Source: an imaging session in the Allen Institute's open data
# Plateaus and pulses: inhibitory neurons in the visual cortex of a mouse in training

A picture flashes for a quarter of a second, the screen goes grey for half a second, and the picture flashes again. One would expect a neuron to show its preference for a picture by answering that flash more strongly. Many inhibitory neurons in this mouse's primary visual cortex did so. About a third, all favouring the same picture, did something else. While that picture was being repeated, they answered each flash no more strongly than usual. Their whole calcium signal instead climbed, over about five seconds, to a plateau on which their ordinary small pulses rode.

The calcium in the inhibitory population carried two signals. A slow one told which picture had been on the screen lately. A fast one jumped when the picture changed, and kept doing so after the mouse had largely given up on the task.

## The circuit and the experiment

Cortical inhibition comes from several families of cells. From other work, parvalbumin cells are fast and inhibit the cell bodies of excitatory neurons, somatostatin cells inhibit their dendrites, and VIP cells mainly inhibit other inhibitory cells. Layer 1, just under the surface, has its own slow-acting types. Here all families were targeted together with the calcium indicator jGCaMP8s, so any family name given to a cell below is a guess.

A four-month-old female mouse was imaged for an hour in eight planes, each 400 µm square, about 11 times a second. The account rests on 359 cells. "Upper" cells are the 187 at 28–160 µm, in layer 1 and the top of layer 2/3. "Deep" cells are the 172 at 202–322 µm, reaching to about the border of layer 4. Signal sizes are percentages of a cell's baseline fluorescence.

The mouse earned water by licking when the picture changed. It was at the training stage where eight natural pictures take over from gratings. Premature licks postponed the next change, so 4,800 flashes held only 139 changes, and a typical stretch of one picture lasted 25 flashes. For the first 50 minutes the mouse was capable but impulsive. It caught 84 of 95 changes, typically within 0.4 s, but also licked at 29% of repeats well into a stretch. In the last eight minutes it caught 4 of 33, and its average speed on the running disc rose from about 3 to 10 cm/s.

Flashes excited 92% of the cells, or 70% on a stricter allowance for stray light from the neuropil, the mesh of fibres around each cell. At most about 5% were clearly suppressed. In extensively trained mice, familiar pictures suppress VIP cells whereas novel ones drive them (Garrett et al., 2020, eLife). The scarcity of suppression here recalls the novel case, although VIP cells are only a minority of inhibitory cells and stray light could hide weak suppression.

## One picture raises a plateau, another a pulse

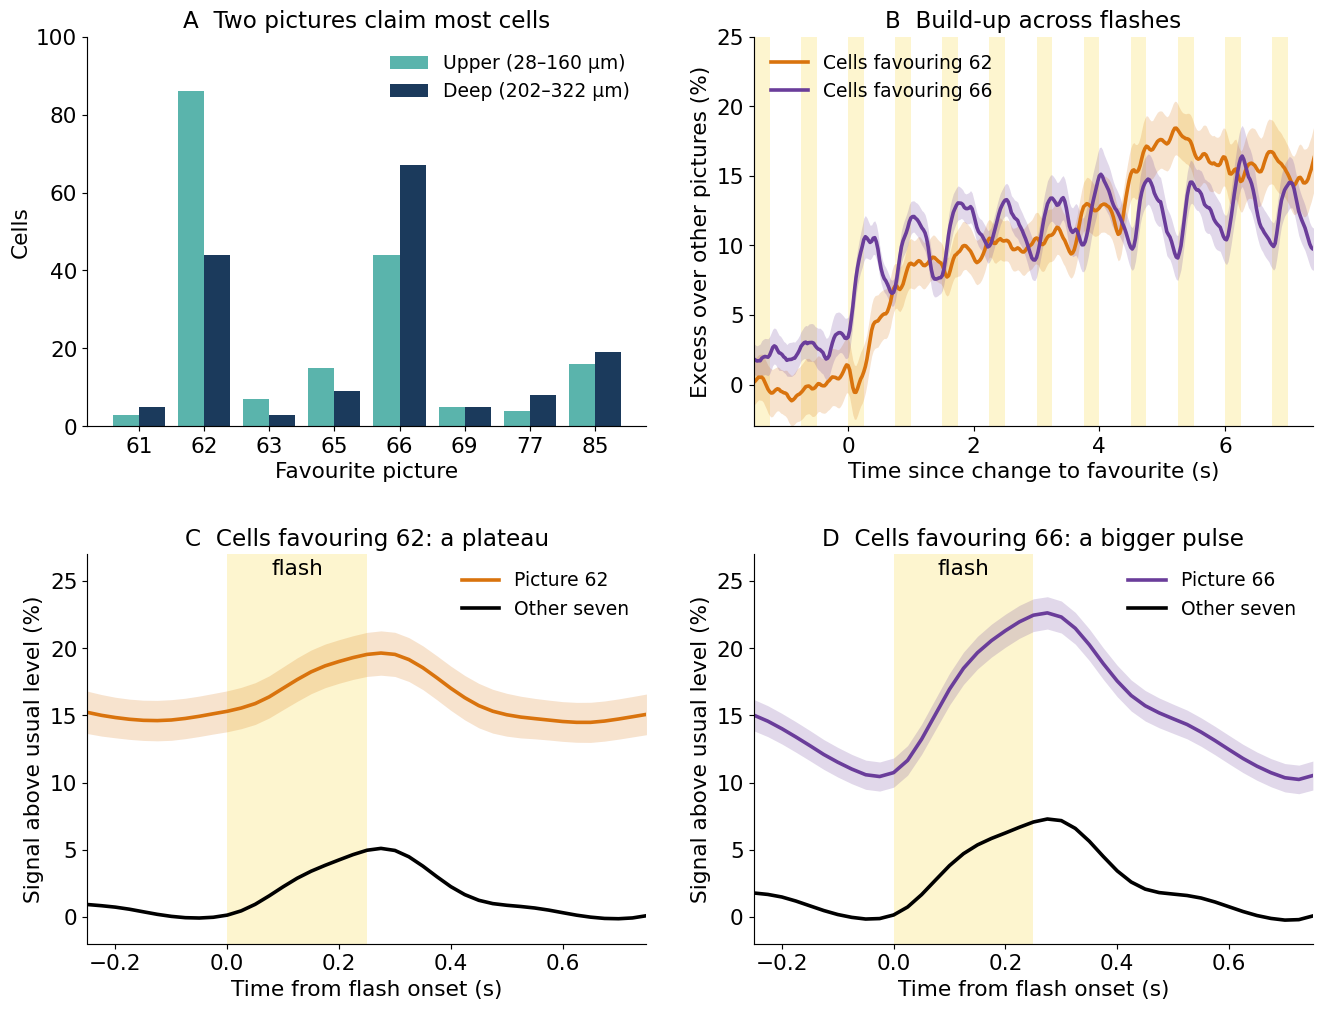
*Favourite pictures, judged at the end of the grey gap (A), and the two ways of preferring one (B–D). Yellow marks flashes and bands are standard errors. In B–D, cells were chosen and measured on separate stretches.*

In 340 cells (95%), the signal at the end of the grey gap depended on which picture was being repeated. This effect was large. The median cell's level differed by 19% between its best and worst pictures (16% when these were picked on other stretches), whereas a repeated flash lifted it by only 4%.

Two pictures, numbered 62 and 66 in the Allen set, claimed most of these cells. Picture 62 was the favourite of 130, including 48% of the selective upper cells and 28% of the deep ones. Picture 66 was the favourite of 111, with the opposite bias: 24% of upper and 42% of deep cells. Judged at the peak of the flash instead, picture 66 led.

Cells favouring picture 66 behaved conventionally. Their rise at each flash grew from 6.5% to 10.7%, and they lost 30% of their advantage over other pictures during each grey gap. That sawtooth is what a burst of spikes followed by slowly fading calcium should produce.

Cells favouring picture 62 sat 15% above their usual level, and were raised in 16 of that picture's 17 stretches. Yet their average rise at each flash was unchanged, at 4.1% against 4.4%, and they lost none of their advantage during the gap (a gain of 2 ± 3%). The advantage reached about half its final size in the first flash cycle, mostly after the flash had ended, and levelled off around the seventh. After the picture was replaced, it took about two seconds to halve.

The difference lay largely in the pictures rather than in two kinds of cell. Under picture 66, the cells that favoured 62 also gave a bigger pulse, by about a quarter. Under picture 62, the cells that favoured 66 gave a pulse about 30% smaller than usual. Of all eight pictures, 62 held the neuropil highest between flashes and lifted it least at each flash.

Movement does not explain the plateau. The mouse did not detectably run or lick more during picture 62. The plateau measured 14–15% during stillness, during running, and in both halves of the hour, and it was still 12% on the stricter allowance for neuropil.

Slow calcium clearance alone also fits poorly. Judging by how the same cells answered other pictures, a plateau built from leftover calcium should have added nearly two percentage points to each rise. The extra drive seems to be spread across the whole cycle, including the time when the screen is blank. One guess is that picture 62 is a weak stimulus for this patch of cortex and releases many cells from inhibition by other interneurons. VIP cells could be among them, since they prefer weak stimuli, are suppressed by strong ones and trade inhibition with somatostatin cells (Millman et al., 2020, eLife). The pictures were not available for inspection, so what makes picture 62 special is unknown. A change in pupil size or arousal peculiar to that picture also remains possible.

## Forty cells name the picture while the screen is blank

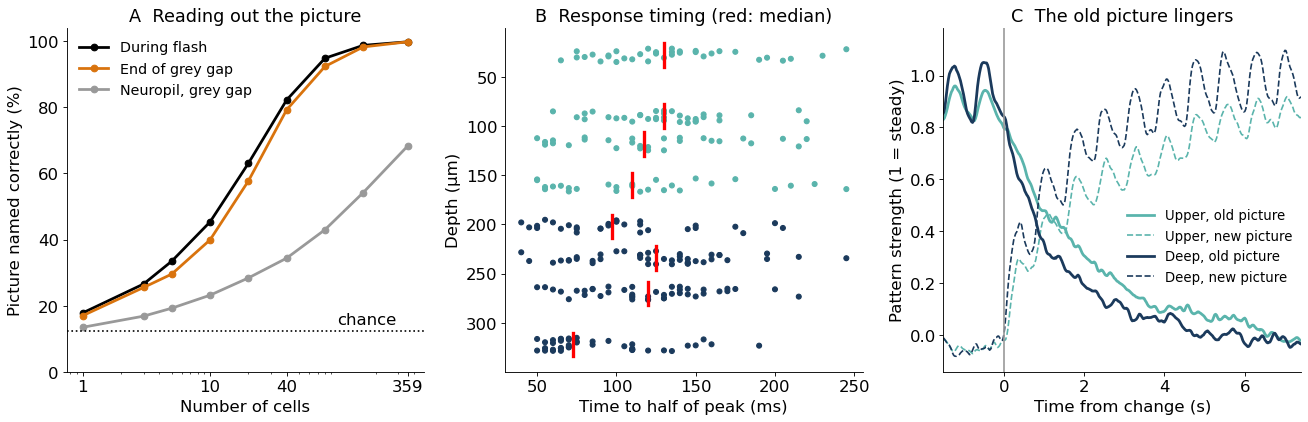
*How well the cells identify the picture (A), how quickly they answer a flash (B), and how one picture's pattern gives way to the next (C).*

Despite the two shared favourites, the cells differed enough to separate all eight pictures. At the end of a grey gap, once a picture had been repeated several times, 10 randomly chosen cells identified it 40% of the time, against a chance level of 12.5%. Forty cells reached 79%, 80 reached 92%, and all 359 reached 99.8%, always on stretches not used to build the readout. Forty cells did barely better during the flash itself (82%). Forty patches of neuropil managed only 34%, so most of the detail belongs to the individual cells.

Preferences held through the hour. A selective cell's profile across the eight pictures correlated at a median of 0.79 between earlier and later stretches, against 0.23 between different cells. The single favourite stayed the same in 56%. A readout built from the first 20 minutes was 94% correct in the last 20, a period that includes the mouse's switch from working to running. Beyond the bias common to the whole field, neighbouring cells shared very little tuning.

Inhibitory neurons in mouse visual cortex are known to be broadly tuned (Kerlin et al., 2010, Neuron), probably because they pool many nearby excitatory cells. Such pooling would explain the shared favourites. Each cell's own stable profile suggests that it samples that pool unevenly.

## The deepest cells answer first and upper cells let go last

At 322 µm, the median well-driven cell reached half of its peak 73 ms after flash onset. At 28 µm it took 130 ms, and both times may share an offset of a few tens of milliseconds. Of 40 such cells in the deepest plane, 23 got there within 75 ms, against 3 of 35 in the topmost. These two planes were scanned simultaneously, and the gap survived the stricter allowance for neuropil. The planes between had medians of 98–130 ms in no tidy order, so the pattern is a cluster of fast cells at the bottom rather than a smooth upward wave. Those cells are plausibly parvalbumin neurons close to the input from the thalamus.

Depth also mattered on the scale of seconds. After a change, the old picture's pattern fell to half strength in 0.8 s among deep cells (95% interval 0.7–1.0) and in 1.5 s among upper cells (1.1–1.9). The slowest planes lay at 90–160 µm, while the topmost took only about a second. For a moment the population therefore described two pictures. At the peak of the first new flash, the cells' levels still named the old picture on 92% of changes, while their rises named the new one equally often.

This lingering need not be a memory held in spikes. Cells that were slow to follow the picture were also slow to follow running (rank correlation 0.45), which points to a property of the cell, such as how quickly it clears calcium. Much of the readout during the grey gap may rest on such leftover calcium. The flat plateau under picture 62 is the best evidence here for anything more.

## A change doubles the response of deep cells and triples that of upper cells

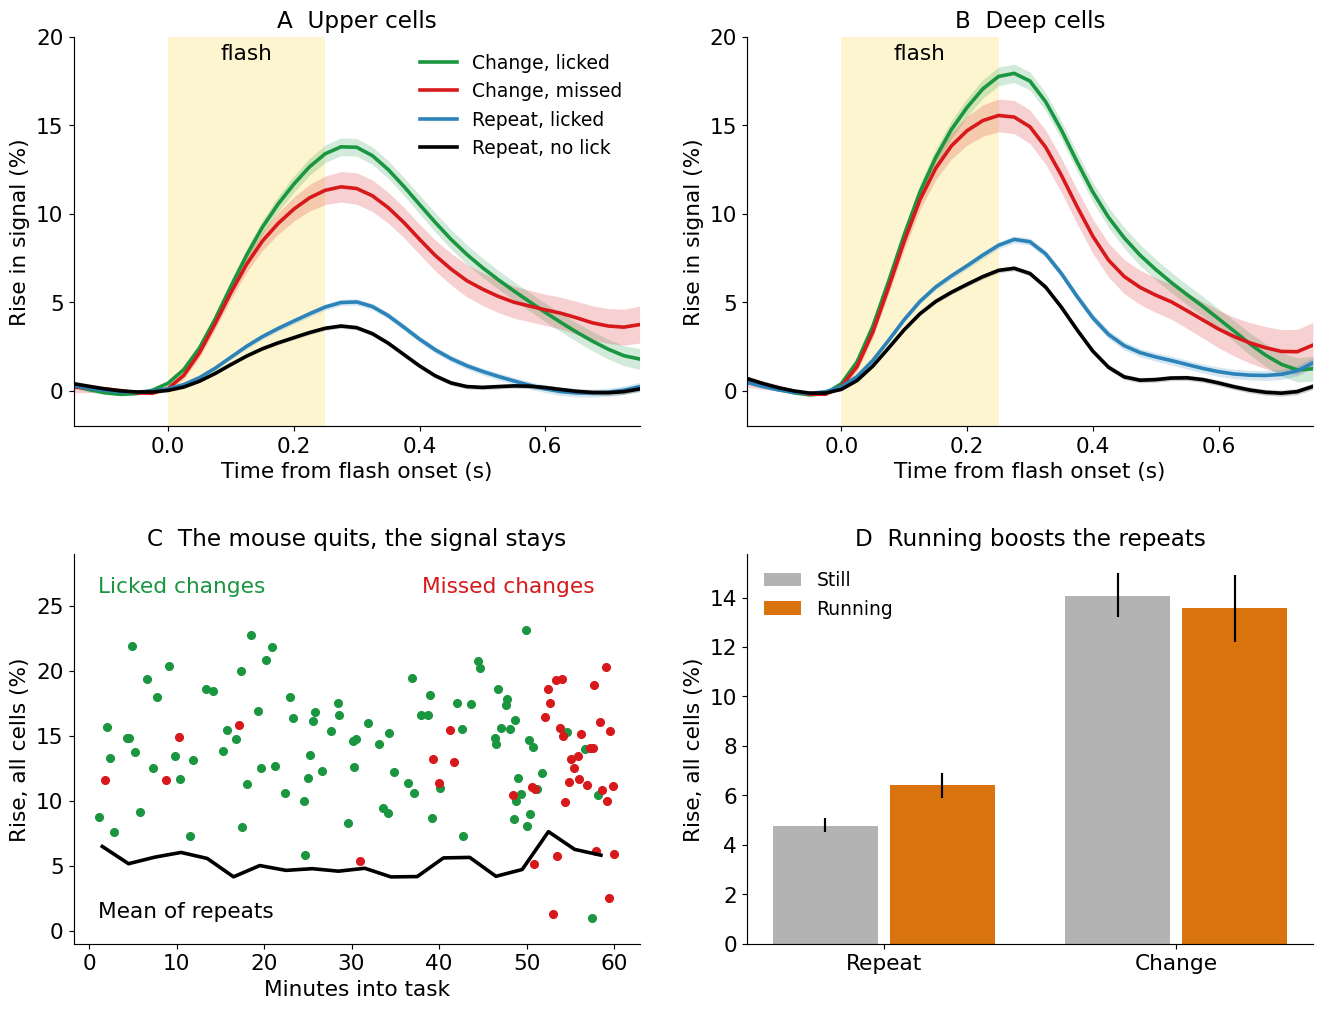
*Responses to changes and repeats (A, B), every scored change through the hour (C), and the effect of running (D). Bands are standard errors and the error bars in D are 95% intervals.*

A changed picture lifted the average cell by 13.5%, against 5.5% for the flash before it. The increase was reliable in 253 cells, and only one cell did the reverse. All eight pictures produced it, and it was already present about 100 ms after onset, well before the typical lick. Ten cells ranked a change above a repeat 84% of the time and the whole population 96% of the time, even for a picture left out when the readout was built.

The response to a change was 3.1 times the response to a repeat in upper cells, and 3.6 times in the topmost plane alone, but only 2.1 times in deep cells. The difference lay mainly in the repeats. On the stricter allowance for neuropil, upper and deep cells answered a change about equally (8.1% and 8.9%), but upper cells answered a repeat half as strongly (2.1% and 4.2%). The ratio stepped down exactly where one of the microscope's two beams took over from the other, so optics may contribute.

The higher ratio did not make upper cells better detectors. A change added about eight percentage points to the response at both depths, and ten upper cells told it from a repeat no better than ten deep ones.

Most of the extra response was gone by the second flash of the new picture, even when no reward or drinking intervened. A slower process was also at work. Changes that ended a stretch of more than 40 flashes evoked 14.9%, against 11.5% after 15 flashes or fewer. Long stretches were also long waits for water, so expectation could contribute.

The likely mechanism is adaptation of the inputs that carry the repeated picture, leaving fresh inputs to carry a new one. In earlier work on this task, a network with depressing synapses matched cortical activity and mouse errors better than a network that held the picture in recurrent activity (Hu et al., 2021, PLoS Computational Biology). Upper cells may answer repeats more weakly because their input has crossed more such synapses, but that is a guess.

## The change signal outlasts the mouse's interest

The cells responded nearly as strongly to the 42 changes the mouse missed as to the 91 it caught, 12.5% against 14.1%. That small gap was not reliable once picture and running speed were taken into account. Twenty-nine of the misses fell in the last eight minutes, when the mouse had largely stopped responding. They still evoked 12.9%, against 5.8% for the preceding flash.

Nor did the cells signal a phantom change when the mouse licked too soon. With the cells weighted to separate changes from repeats, a level that only 5% of repeats exceeded was crossed by 90% of caught changes and 86% of missed ones. It was crossed by just 5% of the 404 repeats that drew a lick while the mouse was working.

The cells were not wholly detached from behaviour. Repeats that drew a lick evoked slightly more than those that did not, 5.8% against 4.6%. The excess came only with licks within 0.45 s, early enough for the movement itself to contribute. Among caught changes, a stronger early response went with a faster lick (rank correlation −0.28, allowing for picture, speed and time). Readiness to act could produce both effects. On the whole, though, this circuit distinguished changes from repeats better than the mouse's licking did. A reasonable guess is that the impulsive licks and the final lapse arose in circuits that decide whether to act.

## Running lifts nearly every cell and narrows the contrast

Running raised the signal in 338 cells (94%) and lowered it in 3. The median cell sat 17% higher during running, about as large an effect as swapping its worst picture for its best. A single shared fluctuation, closely tied to speed (correlation 0.80), accounted for 36% of the population's second-to-second variance. The picture nevertheless remained more than 99% readable in both states. Other work has found that running recruits all three major inhibitory families during visual stimulation (Pakan et al., 2016, eLife), probably through both neuromodulators and increased local excitation.

Running did not scale all responses alike. Running just before a flash multiplied the response to repeats by 1.34 (95% interval 1.23–1.44), more in upper cells (1.63) than in deep ones (1.19). It left the response to changes about the same, at 0.97 (0.86–1.08). A change therefore stood 2.9 times above a repeat in the still mouse, but only 2.1 times in the running mouse.

Running may partly offset adaptation, or a change may already drive the cells or their indicator towards a ceiling. Only 46 changes came during running, but the pattern was much the same without the final lapse (1.37 for repeats, 1.03 for changes). The narrower contrast brought no clear increase in premature licks (30% running, 29% still).

## The apparent lick cells are mostly moving tissue

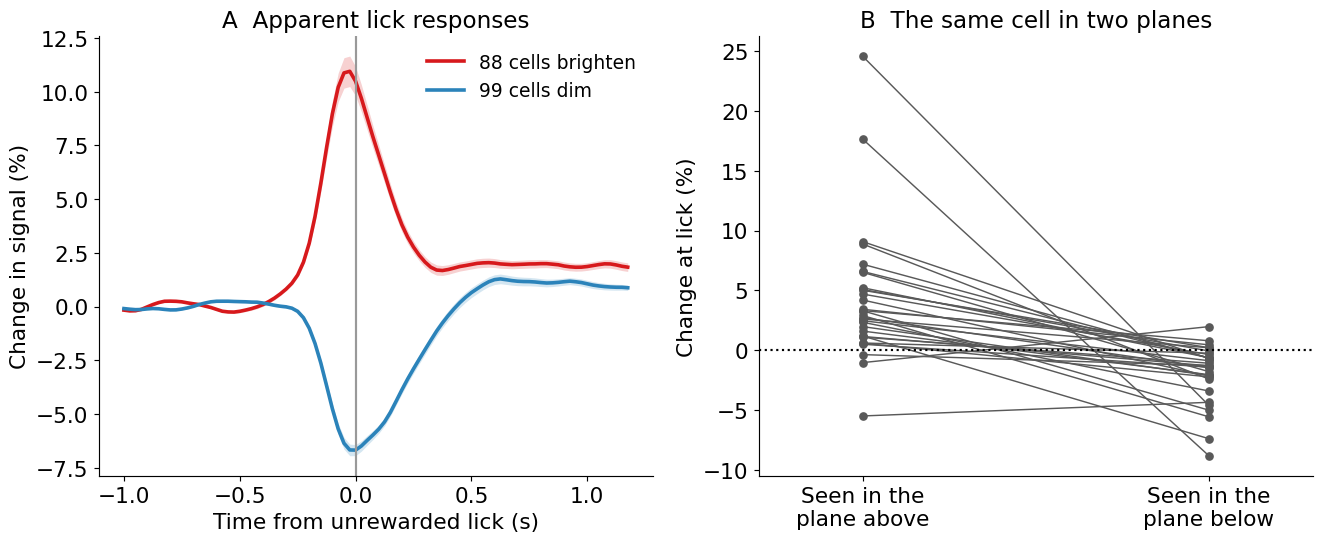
*Cells brighten or dim around a lick (A), but a single cell caught in two planes usually does both at once (B).*

Around unrewarded licks, 88 cells clearly brightened and 99 dimmed, most strongly in the deep planes. The split was highly repeatable and began about 0.2 s before the tongue touched the spout. It looked like a pair of opposed populations preparing a movement.

Thirty-one cells, however, lay between two neighbouring planes and appeared in both. In 24 of them, a lick brightened the upper image and dimmed the lower one, and in 29 the upper image changed more positively than the lower. One neuron cannot fire more and less at the same moment. Most of these cells lay in the upper planes, but the larger deep signals had much the same timing. The tissue evidently shifted upward relative to the focus with each lick, a known hazard of imaging in behaving mice (Ryan et al., 2020, Journal of Physiology). A real lick signal may lie beneath this shift, but the session cannot isolate it.

The same cells support the other findings. Their two images agreed on picture preference (median correlation 0.97), and both brightened with running in 30 of 31. The plateau was just as large away from licks, and the change response appeared even when the mouse missed the change.

## What this session adds

In this one mouse, inhibitory cells in the top third of a millimetre of visual cortex were specific to the picture and differed with depth. The deepest cells were quick, and deep cells followed each flash strongly. Upper cells were slower, answered repeats more weakly, and more often favoured the one picture that raised a plateau, yet both depths signalled a change equally well. A single session cannot say whether training built any of this or will later remove it. The most useful next step would be to learn what in picture 62 raises the plateau, which families it lifts most, and whether they really keep firing while the screen is grey.

